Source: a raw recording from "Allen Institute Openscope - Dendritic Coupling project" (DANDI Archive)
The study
Awake head-fixed mice, free to run on a wheel, watched a screen while a dual-beam two-photon mesoscope recorded two depths of visual cortex at once. Mice were habituated to Gabor sequences and natural movies, whose patterns were violated in later sessions. The study asks whether coupling between apical dendrites and somata depends on how well visual input matches predictions.

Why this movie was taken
It is one of many recordings in that collection, not chosen for what it shows, and may be uneventful. Female mouse 662470 (Rbp4-Cre;Camk2a-tTA;Ai93, 95 days old), primary visual cortex; GCaMP6f in layer 5 pyramidal neurons, brighter when calcium rises. Left: nominal depth 18 µm, aimed at apical dendrites. Right: 351 µm, aimed at cell bodies. Contrast is fixed but set separately per panel; a bright cell can ghost at the same spot in the other panel. Motion-corrected and denoised by the authors; recorded at 9.5 Hz, 3 raw frames averaged per frame, 160 frames, 0 to 50.18 s. Scale not recorded. Movies: 'flower' reversed 0.8-9.8 s, 'worms' reversed 10.8-19.8 s, 'Touch of Evil' reversed 20.8-29.8 s, 'Touch of Evil' forward then reversed 30.8-39.8 s, 'worms' forward then reversed 40.8-49.8 s; blank between. Mean running speed 0-4 cm/s.

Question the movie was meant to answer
How does calcium activity in each plane vary over time, and does it relate to the movies, their playback direction or running?

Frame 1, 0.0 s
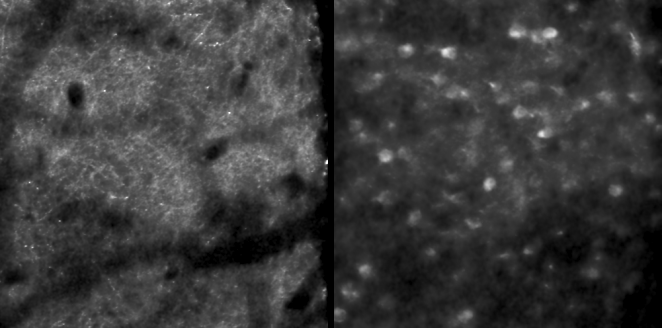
Layer 5 pyramidal neurons span these two planes: their somata sit in the deeper one, and their apical tufts branch in the shallow one, just below the pia. Sodium spikes at the soma open voltage-gated calcium channels, and from other work the tuft can add its own calcium spikes, driven by NMDA receptors and calcium channels, when feedback from higher areas arrives in layer 1. GCaMP6f reports the resulting calcium, decaying over hundreds of milliseconds, so it smooths over single spikes. The experiment asks whether predicted or violated visual input changes how tightly tuft and soma activity are linked, here using reversed and switched natural movies.

At this moment the screen is blank, about 0.8 s before the first movie, so this is a spontaneous reference state. The tuft plane holds a dense mesh of fine processes with scattered bright points and short segments, interrupted by blood vessels. In the deeper plane a few dozen somata stand out from diffuse neuropil, several much brighter than the rest. One frame cannot separate recent firing from high indicator expression or resting calcium. The dimmer lower tissue is probably shadowed by the large overlying vessel. No tuft can be traced to its soma here.

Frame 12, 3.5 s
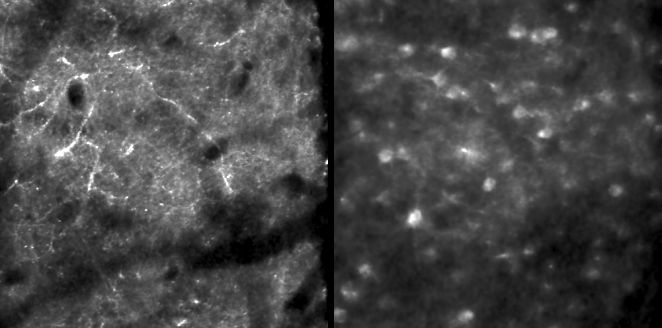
By 3.5 s, at least one layer 5 neuron, and probably several, has fired strongly enough to load much of its tuft with calcium. Long, continuous branches around and beyond a penetrating vessel light up within about 0.7 s, after roughly a second of quiet in the tuft plane. Such near-simultaneous filling of many branches suggests a burst of back-propagating spikes, perhaps with a tuft-wide calcium spike, rather than isolated synaptic inputs, though these frames cannot tell which came first.

In the deeper plane, one soma brightens in the same frame while most stay steady. A hazy central spot also appears, perhaps an apical trunk or a ghost of the tuft signal at the same spot. Coupling is plausible, but no branch is traced to a soma.

Smaller tuft patches flashed at 0.6 s, before the movie, and at 1.3 s, when another soma brightened and then faded over about a second. Activity is thus sparse and partly spontaneous; one event 2.7 s into reversed 'flower' cannot be called a response to it.

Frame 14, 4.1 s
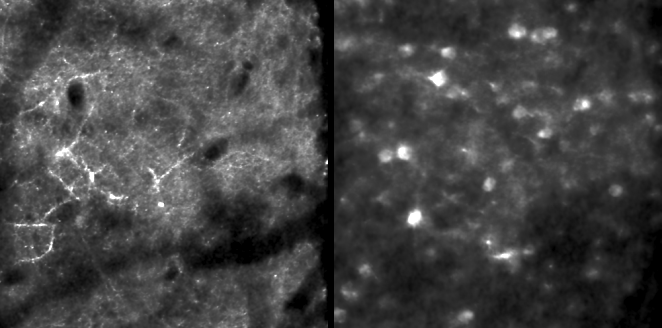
A second, partly overlapping tuft population takes over from the first, so the layer 5 neurons are firing in staggered succession rather than all at once. By 3.8 s calcium fills a Y-shaped branch, a chain of branches below the vessel and a looping branch near the edge. By 4.1 s most of the first set has faded, including the long branch reaching the second vessel. Brief spike bursts, followed by calcium extrusion and indicator unbinding, would explain this rapid turnover.

Somata also join one by one: an already bright cell surges at 3.8 s, another climbs through 4.1 s, and a third, silent until then, brightens only at 4.1 s. The second tuft set and the surging soma coincide, so back-propagating spikes could link them, but no branch connects them here. The hazy central spot fades as well, more slowly than the matching tuft segment, which slightly favours a real process over a ghost. 'Flower' continues throughout, so any link to particular movie content is untested.

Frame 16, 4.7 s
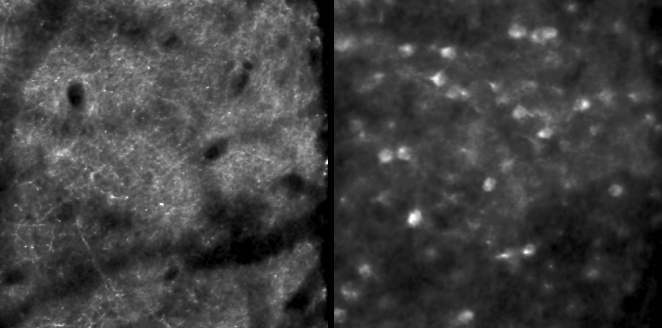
The second tuft event ends quickly: calcium leaves most of the branches within about 0.3 s, and by 4.7 s the Y-shaped branch has sunk into the neuropil and the looping branch is barely visible. Uniform loss across branches suggests that firing has stopped and calcium is being pumped out. A few short, thick segments keep some signal, perhaps because they clear calcium more slowly.

The somata lag behind. The star-shaped cell and one of a close pair stay bright at 4.4 s, then dim by 4.7 s, while another remains bright. Larger volume relative to membrane would slow clearance, but continued firing could too, so this lag alone does not show uncoupling.

Activity also moves on: a soma beside a fading elongated profile brightens, and a thin tuft branch reaching across the large vessel strengthens weakly. Nothing links these two. All this happens within reversed 'flower', so brief, staggered firing need not reflect a change of movie.

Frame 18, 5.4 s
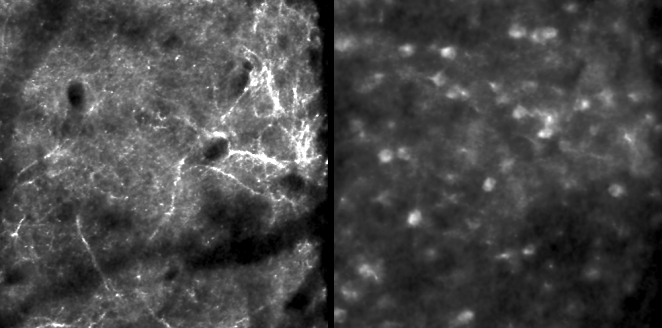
The largest tuft event so far builds over two steps, probably because several layer 5 neurons fire bursts and calcium keeps entering their tufts. At 5.0 s calcium fills the thick branch leaving the central vessel, and the thin branch that had been strengthening across the large vessel surges. By 5.4 s the thick branch and the dense arbors near the edge are brighter still, and new branches join below the central vessel and on the opposite side, while the early branch and its neighbours beyond the large vessel already dim. GCaMP6f rises faster than this, so continued growth suggests prolonged bursts or tuft calcium spikes, with staggered recruitment.

At least one soma takes part: a cell near the central vessel starts rising at 5.0 s and surges at 5.4 s, in step with the thick branch, so a back-propagating burst could link them, though nothing is traced. The star-shaped cell keeps fading, and a cluster far from the bright tufts brightens. One or a few somata cannot account for this many arbors, so most parent cells probably lie outside the deeper plane. Fainter deep signals mirror the tuft branches and even the vessel outline, so those are likely ghosts. The mouse is running slowly, averaging 2 cm/s over these seconds; in other work running raises tuft calcium in these neurons (PMC6974354).

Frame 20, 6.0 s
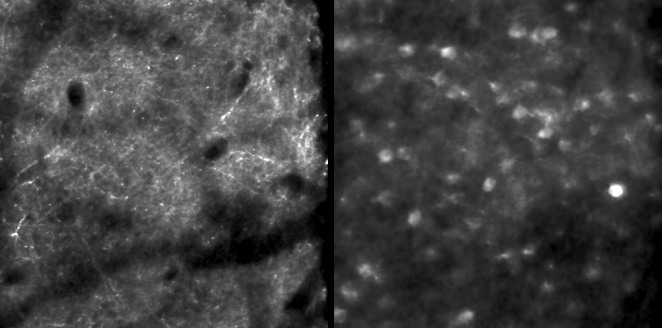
The layer 5 tufts now switch off, with different branches ending at different times, which supports several neurons contributing. The thin branch across the large vessel has nearly gone by 5.7 s, and the branch below the central vessel weakens. The dense arbor near the edge and the straight branch running between the two vessels stay bright until then, so calcium entry there probably lasted longer. By 6.0 s both have dimmed and the thick branch leaves only a faint trace, as clearance overtakes entry.

As the tufts empty, one soma brightens at 5.7 s and surges at 6.0 s, probably from a strong spike burst. Its rise comes after the tuft peak, so it is unlikely to have driven that event by back-propagation. No bright tuft accompanies it; its tuft may lie outside the view, or its spikes may not have loaded it. The branch-like deep signals fade with the tufts, further supporting ghosting. 'Flower' is still playing throughout.

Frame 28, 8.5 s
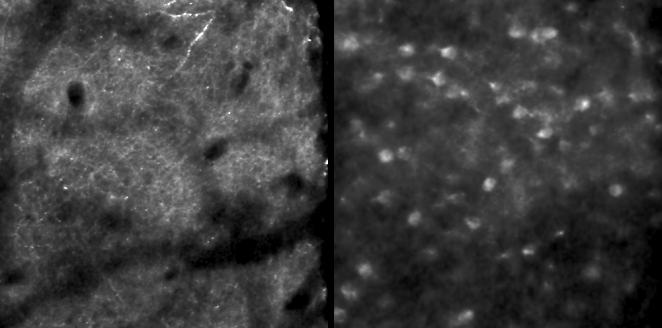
The layer 5 network shifts to staggered firing, in which some somatic bursts coincide with tuft filling and others do not. By 6.3 s the last tuft branches have emptied and the surging soma is losing its signal, as expected if its burst ended and calcium was cleared.

At 6.6 s a further tuft event flashes: calcium fills a branch running across the large vessel, finer branches beyond it and some scattered segments, and most has cleared by 6.9 s. A second soma surges in the same 6.6 s frame, stays high to 6.9 s and then fades over about a second. A shared burst could explain both, although the branch is not traced to the cell. A weaker somatic rise at 6.9 s and a small profile that peaks at 7.6 s have no visible tuft partner. Back-propagating spikes weaken along layer 5 dendrites, so brief bursts may load the tuft poorly, but those tufts could also lie outside the view.

At 8.5 s a tuft lights up abruptly: a forked branch far from the earlier arbors fills within about 0.3 s, probably from a burst or a local dendritic spike. The star-shaped soma and a neighbour are modestly bright, after starting to rise by 8.2 s, but neither is traced to the branch. 'Flower' has not changed.

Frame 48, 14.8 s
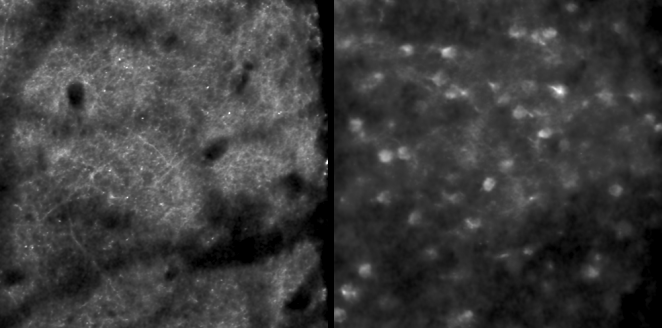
The layer 5 network passes through a quieter spell, then fires again about 2.5 s into reversed 'worms'. The forked tuft has emptied by 9.5 s; one soma surges at 9.2 s and the star-shaped cell brightens at 9.5 s. This still falls within 'flower', so the switch of movie did not trigger it. Both somata decay through the blank. From 10.1 to 12.9 s neither plane shows a strong event, and only one soma rises weakly, 0.6 s after 'worms' starts, so the new movie draws no prompt population response here.

At 13.3 s calcium begins to fill a long dendrite from beside a penetrating vessel, across the large vessel, to its terminal branches; it is fullest at 13.6-13.9 s, with other branches beyond the central vessel joining briefly. Such extensive filling suggests a burst or a regenerative dendritic spike. An edge soma rises at 13.3 s and peaks at 13.6 s with the dendrite, making coupling plausible but untraced; one of a close pair brightens more weakly. By 14.8 s the dendrite is nearly empty and the edge soma has largely faded, while another soma, which surged at 14.2 s with no comparable tuft event, is still bright.

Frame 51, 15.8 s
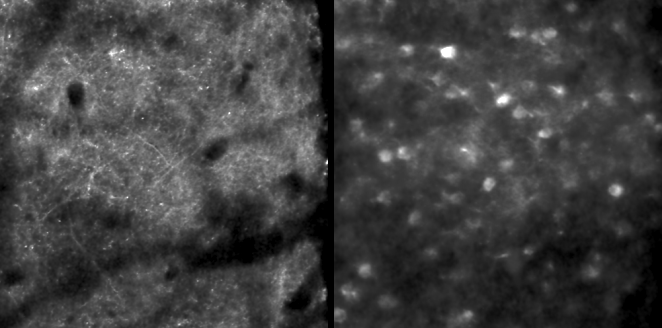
Several layer 5 neurons fire in quick succession about 5 s into reversed 'worms', and their somata load before any new tuft signal appears. The cell near the far side begins rising at 15.1 s and peaks at 15.5 s. By then two other somata have surged together, and both stay bright at 15.8 s while the first begins to dim. Sustained spike bursts would explain this, though slow somatic clearance also helps hold the signal. The soma most active at 14.8 s keeps fading.

Only at 15.8 s do short tuft segments flash above and beside a penetrating vessel, while the central branches sharpen slightly. Back-propagation takes milliseconds, so the first spikes should have loaded these tufts sooner; later spikes in the bursts, other neurons or local input are all possible.

The hazy central profile also reignites at 15.8 s with a bright core. No equally bright tuft structure sits at that spot, so a real process, perhaps an apical trunk, again seems plausible. Nothing marks a change of movie.

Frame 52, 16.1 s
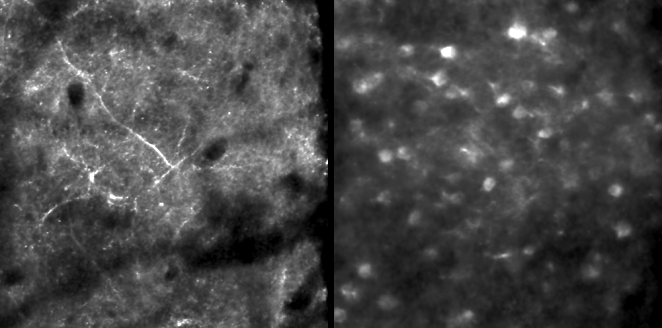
Several layer 5 tufts now load strongly with calcium, so the faint flashes at 15.8 s were probably the leading edge of a larger event. Within about 0.3 s, calcium fills the long branch running past one penetrating vessel to the fork beside the central vessel. Curved branches and short, thick segments further off fill too. Such extensive filling again suggests spike bursts, perhaps with regenerative dendritic spikes.

This time a new set of somata surges in the same frame: a previously dim cell becomes one of the brightest, while a neuron in another part of the plane, an elongated profile and a cell near the far side also rise. Back-propagating bursts could therefore link the two planes, though no branch is traced to a soma. The earlier far-side cell fades, and one previously paired soma dims while the other stays bright, so recruitment remains staggered.

The hazy central profile does not grow with the nearby tuft branch, which further favours a real process over a ghost. Reversed 'worms' continues unchanged.

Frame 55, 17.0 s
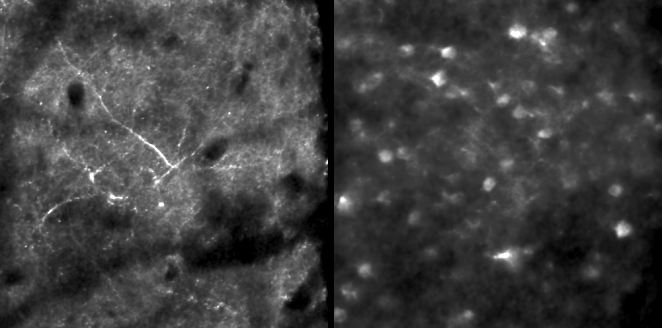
The largest tuft of this bout keeps loading until 16.4 s, then slowly clears, so its burst probably outlasted the first 0.3 s. The long branch thickens with signal at 16.4 s as side twigs, branches beyond the central vessel and one below it join in. Most then fade, but the long branch is still clearly visible at 17.0 s. The curved branch near the edge stays strong while the long one declines, probably because it belongs to another neuron.

The star-shaped soma and a cell near the far side surge at the tuft's peak and remain raised, and the elongated profile climbs to about 16.7 s. Shared bursts could explain this, but nothing is traced. A further edge soma fires last, bright only by 17.0 s.

The hazy central core dims as the long branch peaks, supporting a real process; a faint deep line matching that branch is probably a ghost. Reversed 'worms' is still playing.

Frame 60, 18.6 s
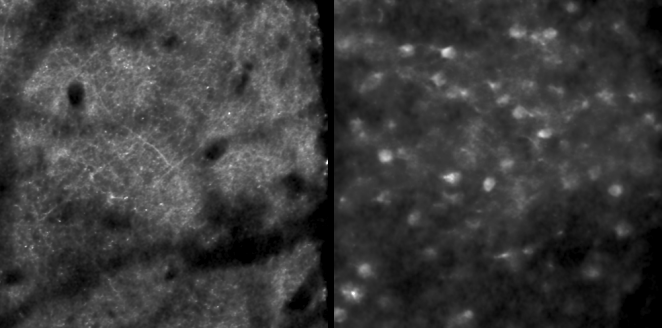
The layer 5 bout ends as calcium clears from the tufts and then, more slowly, from the somata. The long and curved branches lose most of their signal together between 17.0 and 17.4 s, probably because firing has stopped in the neurons involved. From 17.7 s the long branch holds a faint, almost steady trace, which may be residual calcium or simply resting indicator in a thick process. The edge soma has nearly emptied by 18.0 s, while the elongated profile, star-shaped cell and far-side cell decline over a second or more. Several round somata barely change throughout, so their brightness more likely reflects high indicator or resting calcium than shared bursts.

Two other somata then fire: a dim central one starts rising at 18.3 s and strengthens by 18.6 s, when a cell near the plane's corner flares. No tuft branch brightens with either, so their spikes may load the tufts weakly, or their tufts lie outside the view. Reversed 'worms' is still playing, so both the decline and the new firing occur without a change of movie.

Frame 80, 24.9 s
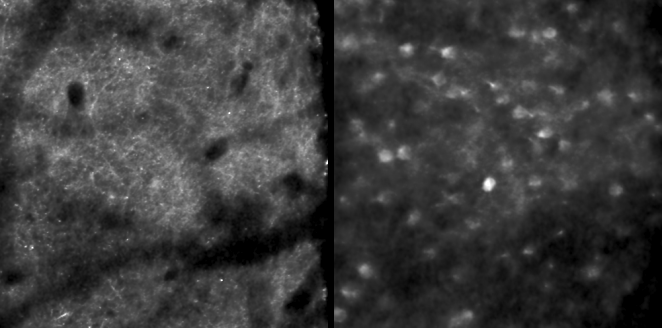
The layer 5 network renews its firing in different cells. By 19.6 s, still within 'worms', the dim central and corner somata have faded while three others surge, and these fall by 20.8 s as 'Touch of Evil' starts reversed. The long branch's faint trace has also vanished by then, so it was calcium rather than resting indicator.

A forked dendrite beside the penetrating vessel and a round soma then rise together. The dendrite fills from 21.8 s, peaks at 22.1 s, partly empties by 22.4-22.7 s, refills at 23.0 s and fades. The soma reaches the top of the display range, which hides its peaks, but the glow around it follows the same course: up to 22.1 s, down by about half, up again at 23.0 s. Two bursts about 0.9 s apart, each carried into the tuft or shared with a dendritic spike, would explain this, and make these the best candidate for one neuron, although no branch is traced between them. The soma clears more slowly and is still bright at 24.9 s.

At 23.4-23.7 s other tuft branches brighten near the edge, beyond the central vessel and across the large vessel, and another soma surges at 23.7 s; most of this tuft signal has cleared by 24.9 s. One switch of movie cannot establish a stimulus response.

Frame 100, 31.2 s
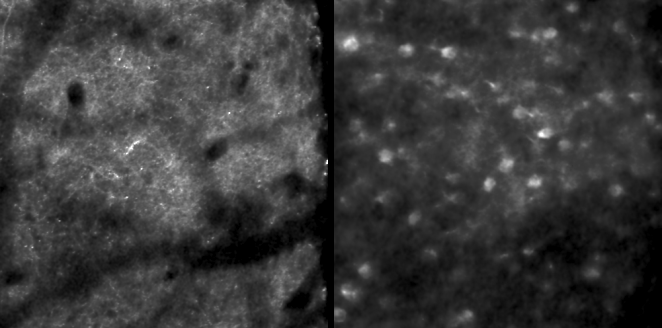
The layer 5 network fires one soma after another while the mouse runs (mean 4 cm/s, 25.0-27.5 s), then produces two extensive tuft events late in reversed 'Touch of Evil'. The round soma holds a raised signal to about 26.5 s and then subsides. Somata fire in turn from 25.9 to 27.1 s while only a short branch beyond the central vessel flashes at 25.9-26.2 s, so running does not by itself bring a large tuft event.

At 27.5 s calcium fills several separate branches, one below the central vessel and others around the far vessel; by 27.8 s the signal has shifted to the edge arbor, as if different neurons fired in succession. An edge soma rises in the same 27.5 s frame.

At 28.7 s a branching arbor near the penetrating vessel fills and one soma surges with it; at 29.0 s a separate edge dendrite fills strongly and a second, distant soma surges. These matched onsets make shared bursts plausible for each pair, but no branch is traced to a soma. The arbor has emptied by 29.7 s. A central soma and an edge soma then fire during the blank, at 30.0-30.3 s, so no movie needs to be playing. By 31.2 s, 0.4 s into forward playback, another tuft segment is bright while the central soma declines; one coincidence cannot separate response from spontaneous activity.

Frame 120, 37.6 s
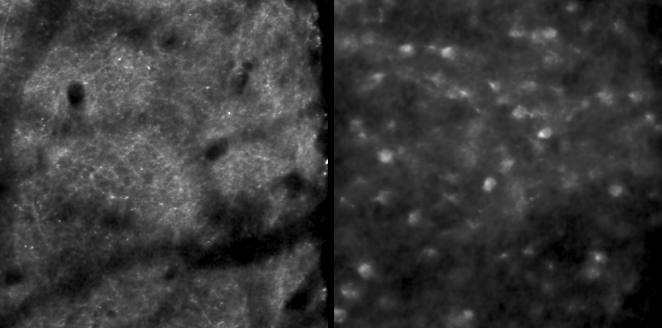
The layer 5 network falls into a quieter spell during 'Touch of Evil', with mostly isolated firing and one extensive tuft event. The bright tuft segment lasts to 31.6 s, when a soma below it in brightness until then flares, and both have faded by 32.2 s. The edge soma and the central soma have also lost most of their signal, as expected when bursts end and calcium is cleared.

A far-side soma then fires abruptly at 33.8 s and is mostly cleared by 34.7 s; only small, scattered tuft spots accompany it, so its spikes loaded the imaged tufts poorly or its tuft lies outside the view. At 36.9 s calcium fills a long chain of branches along the edge and a separate dendrite beyond the large vessel, and both fade through 37.2 s. No soma brightens with them. In other work almost every tuft transient in these cells also appears at the soma (PMC6974354), so their somata probably lie outside this plane. A small cell in the dim, vessel-shadowed tissue flares only at 37.6 s, too late to have driven the tufts by back-propagation.

If playback reverses midway, near 35.3 s, no population-wide change follows at once; the tuft event comes 1.6 s later, and one such delay cannot show a response. Several somata stay bright throughout, more consistent with high indicator or resting calcium than with new bursts.

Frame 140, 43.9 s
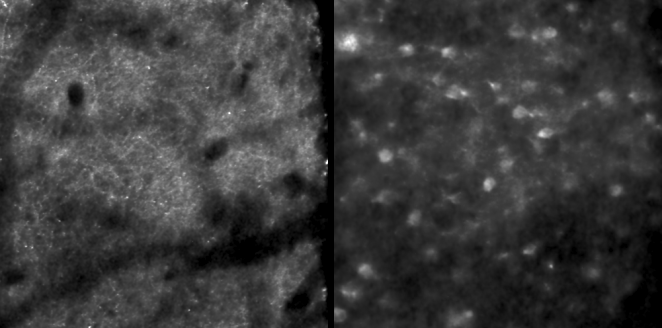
The layer 5 network keeps firing in isolated bursts, mostly one cell at a time. The cell that flared in the shadowed tissue has faded by 38.5 s. A far-side soma fires from 39.5 s and peaks at 39.8 s, starting while 'Touch of Evil' still plays. The rounded patch at its matching position in the tuft plane is probably its ghost, not dendritic activity. Its signal has largely cleared by 40.7 s.

One tuft does engage: a branch with side twigs near the edge is faintly visible at 39.8 s, fills strongly at 40.1-40.4 s together with branches across and beyond the large vessel, and has lost most of its signal by 40.7 s. A soma at another edge surges in the same 40.1 s frame, peaks at 40.4 s and then declines more slowly, so a shared burst is plausible, though nothing is traced. This event falls in the blank just before 'worms', so that movie cannot have caused it.

Little happens after the movie's onset until a corner soma surges at 43.9 s without an extensive tuft event. Slight outline changes in several steady somata probably reflect a small depth shift, not firing.

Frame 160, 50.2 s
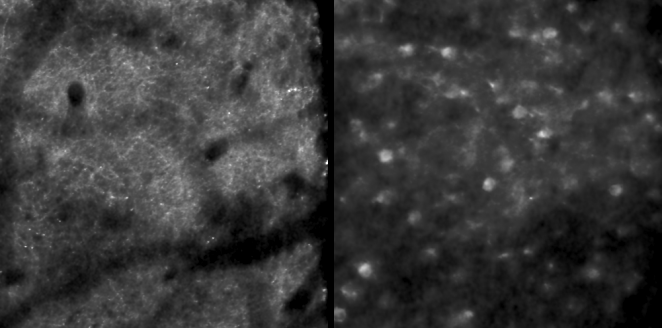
The layer 5 network briefly recruits several neurons together, then returns to isolated firing. The corner soma has emptied by 44.8 s; a small cell in the shadowed tissue fires at 44.2-44.5 s and is fading by then. Little is active at 46.1 s. One of the close pair rises at 46.4 s and peaks at 46.7 s; at 47.0 s an edge soma, the elongated profile and a few scattered cells rise in the same frame. Shared input could synchronise this second group, but the pair cell fired before it. No extensive tuft event appears, so their spikes probably loaded the imaged tufts poorly, or their tufts lie elsewhere. Most have faded by 48.0 s.

If playback reverses midway, near 45.3 s, this comes 1.1-1.7 s later, so an immediate population response is not supported.

The edge soma fires again at 48.3-48.6 s. Another soma rises at 48.6 s, peaks at 48.9 s and is still slightly raised at 50.2 s. A short tuft branch near the edge lights up at 49.9 s, just after the movie ends, and grows slightly by 50.2 s. Its restricted extent fits local dendritic calcium entry or the start of a larger event. The mouse has stayed still throughout this stretch, so none of this firing needs running.

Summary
Layer 5 pyramidal neurons carry somatic spikes up into apical tufts, which can also generate their own calcium spikes; GCaMP6f reports the calcium from both. In this recording activity was sparse and staggered on a steady background. Tufts filled in extensive, brief events, probably from spike bursts or dendritic spikes. Successive sets of branches lit up from 3.5 s, the largest event peaking near 5.4 s and emptying by 6.3 s, with a short one at 6.6 s. Further events came at 8.5 s, 13.6 s and 16.1-17.0 s, then, smaller, at 22.1-23.7 s, 27.5 s, 28.7-29.0 s, 36.9 s and 40.1-40.4 s.

Somata fired in changing combinations. Some rose with tuft events (5.4, 6.6, 13.6, 16.1, 22.1, 28.7, 40.1 s). Others surged without an extensive one in view (6.0, 33.8, 43.9, 47.0 s), and their calcium generally cleared more slowly. After 31 s most firing was isolated. By 50.2 s both planes resembled the opening state, apart from one slightly raised soma and a short active tuft branch.

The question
The movie answers this partly. Calcium clearly varies in both planes: tuft events mostly clear within about a second, while somatic signals often last longer. No consistent link to movie or direction appears. Large events arose well inside movies (5.4, 16.4 s), others in blanks (30.3, 40.1 s), and no switch brought a prompt population response, though each occurred once.

Running fits better, but not tightly. The two largest bouts fell in the slow runs of 2.5-7.5 s (2 cm/s) and 15.0-17.5 s (3 cm/s); running periods held about 60% of the tuft activity in 20% of the time. The fastest run, 25.0-27.5 s (4 cm/s), brought mainly somatic firing, and events at 13.6, 28.7, 36.9 and 40.1 s came while the mouse was still. Other work finds that running raises tuft calcium without changing soma-tuft coupling (PMC6974354). Three short bouts, known only as 2.5 s means, cannot show which came first. Coupling stays open because no branch was traced.

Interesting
1. A round soma and a forked dendrite rose, dipped and rose again together at 22.1 and 23.0 s, as one neuron firing two bursts would. The shared timing is fairly certain; their identity as one cell is not. Tracing a sparsely labelled cell from soma to tuft would decide.

2. At 36.9 s tuft branches filled with no somatic rise, the animal still. A tuft spike without somatic firing is possible, but a parent soma outside the plane is likelier, since tuft transients nearly always appear at the soma in other work (PMC6974354). Imaging soma and tuft of the same cell would separate these.

3. A hazy central profile in the deep plane reignited at 15.8 s without an equally bright tuft structure there. It may be an apical trunk, with moderate confidence, although other deep signals looked like ghosts. Imaging each plane alone, plus a depth stack, would decide.

